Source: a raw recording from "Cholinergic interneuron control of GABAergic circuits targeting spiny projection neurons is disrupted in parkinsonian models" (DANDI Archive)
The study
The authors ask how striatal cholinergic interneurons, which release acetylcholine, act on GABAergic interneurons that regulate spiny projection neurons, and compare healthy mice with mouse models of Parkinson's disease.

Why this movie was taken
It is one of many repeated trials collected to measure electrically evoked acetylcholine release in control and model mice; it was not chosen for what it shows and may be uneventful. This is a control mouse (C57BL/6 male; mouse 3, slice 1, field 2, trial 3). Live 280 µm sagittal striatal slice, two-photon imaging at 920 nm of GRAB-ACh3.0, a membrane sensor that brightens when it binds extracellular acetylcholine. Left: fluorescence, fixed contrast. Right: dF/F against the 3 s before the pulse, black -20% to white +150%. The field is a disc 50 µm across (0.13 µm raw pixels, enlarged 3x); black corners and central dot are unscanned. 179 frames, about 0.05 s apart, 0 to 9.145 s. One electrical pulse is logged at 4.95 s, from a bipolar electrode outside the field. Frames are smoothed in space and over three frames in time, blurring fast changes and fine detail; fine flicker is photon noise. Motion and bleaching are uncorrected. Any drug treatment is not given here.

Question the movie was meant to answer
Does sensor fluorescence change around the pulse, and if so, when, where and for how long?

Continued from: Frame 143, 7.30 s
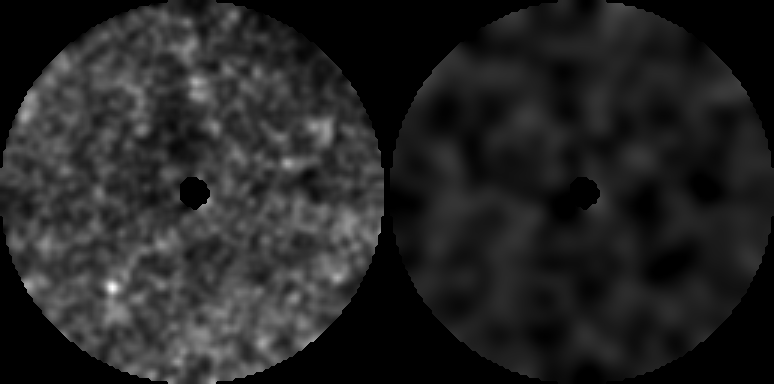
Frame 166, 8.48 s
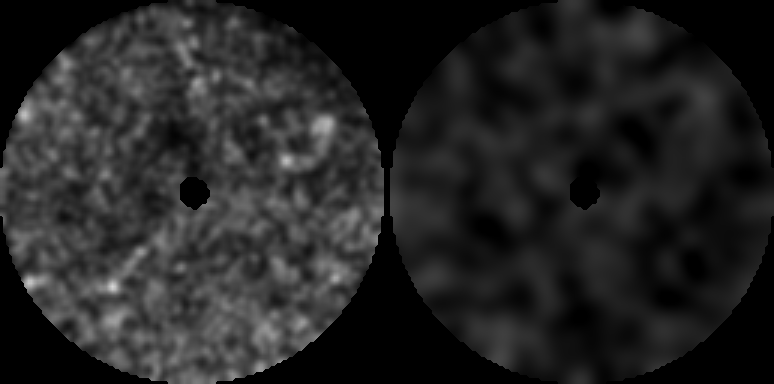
The neuropil remains at rest to about 3.5 s after the pulse, with no delayed or repeated rise in acetylcholine. Sensor dF/F flickers around zero without a shared slope, so after the single evoked transient the tissue holds its pre-pulse level. Ongoing spontaneous release is neither shown nor excluded.

A weak patch at the presumed soma's edge at 7.50 s is gone by 7.71 s. A dip in the neuropil beside the soma at 8.07 s partly overlaps another at 8.27 s, then is lost by 8.48 s. These samples share no raw frames, so one noisy frame cannot explain both, but separate fluctuations or a slight focus change could. A local fall in acetylcholine would need a stronger, lasting sign.

The hook, reduced to separate puncta at 8.07–8.27 s, is an open curve again at 8.48 s, and the neurite is a clear line. Puncta aligned beyond the soma, joined by a faint strand at 8.48 s, may mark another fine process.

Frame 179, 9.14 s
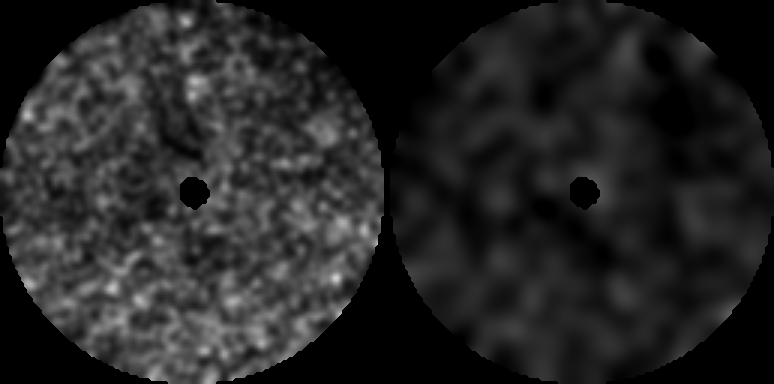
The neuropil ends the recording at rest, still without a second rise in acetylcholine about 4.2 s after the pulse. A weak dF/F patch beside the centre at 8.58 s has largely gone by 8.68 s, too brief and faint to call release. At 9.14 s a broader dip covers the dim tissue between the hook and the rim, where the hook has also lost its clear outline. The last sample has fewer neighbouring frames to smooth with and looks grainier, so noise is likelier than a local fall in acetylcholine.

Puncta beyond the presumed soma keep their alignment throughout, which strengthens the case for a second fine process.

Overall, one pulse evoked one shared acetylcholine transient: the sensor crested at about 60% dF/F within about 0.1 s, halved some 0.17 s later and was near rest by 0.65–1.15 s. The field then held 2–3% below its reference, in keeping with slow bleaching. Synchronous release followed by rapid clearance explains the transient well, but this trial tests neither acetylcholinesterase nor any effect on GABAergic interneurons.

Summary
Cholinergic interneuron axons branch densely through striatal neuropil, and GRAB-ACh3.0 reports when the acetylcholine they release reaches sensor membrane. From 0 to about 4.8 s the field as a whole was at rest, dimming slowly by about 1% per second, probably from bleaching. One local brightening, beside a membrane-rich cluster at 2.8–3.25 s, stood clear of the flicker. Around the pulse logged at 4.95 s, acetylcholine rose across the whole field. The first hint at 4.88 s is smoothing carrying the onset backward; the clear rise at 4.93 s fits a pulse falling within that frame's scan. Average dF/F reached about 55% at 4.98 s and 60% at 5.03 s, was falling by 5.09 s, had halved by about 5.20 s and was near rest by 5.6–6.1 s. No second rise followed up to 9.14 s, and the final level, 2–3% below reference, continues the slow dimming. Synchronous release from many varicosities, then hydrolysis and diffusion, is the likeliest sequence. In other striatal slices, a compound that inhibits acetylcholinesterase lengthened such signals (PMC13449880), and modelling gives diffusion a large part near release sites (PMC8878708). Sensor unbinding and smoothing also shape the time course, so free acetylcholine was probably briefer.

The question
The movie clearly shows that sensor fluorescence changes around the pulse: nearly the whole neuropil brightens, starting by 4.93 s, cresting at 4.98–5.03 s, falling through 5.09–5.39 s and essentially ending by 5.6–6.1 s. The hook-shaped process and the puncta beyond the presumed soma respond least, gaining only about 15%. The soma also looks low, but damping of dim tissue exaggerates this. The answer is only partial for finer detail: smoothing and scan order blur the onset, peak and rise order, and individual release sites are not resolved. One control trial cannot show reliability, a disease difference or any effect on GABAergic interneurons.

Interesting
First, at 4.93 s the centre brightened before the rim, yet by 5.03 s both were equal. The same order appears in other control fields, so scanning from rim to centre around the pulse probably explains it, and no true front is seen. I am confident that the response is widespread, but not of its trigger: direct axonal excitation or nicotinic coupling could recruit varicosities together. Faster line scans, tetrodotoxin and nicotinic or glutamate blockers would test this.

Second, the bright hook and the puncta beyond the soma barely responded, while the equally bright neurite punctum and the cluster rose by about half. Intracellular sensor, light from something other than working sensor, or weak local release could explain this. The tissue pattern held steady, so focus is a weaker explanation. My confidence is moderate that the difference is real and low for its cause. Repeated trials, z-stacks, a structural label and bath-applied carbachol would separate these.

Third, the tissue beside the membrane-rich cluster brightened by up to 40% over about 4 µm without stimulation, rising and fading within half a second. It was the strongest local change outside the evoked response, and the neighbouring field of the same slice shows one comparable event. Spontaneous release from a few varicosities is a good candidate; chance noise is unlikely, but local movement could mimic it. Confidence is moderate at best. Recurrence at the same site, its loss under tetrodotoxin or a muscarinic antagonist, and absence in a binding-dead sensor would support release.

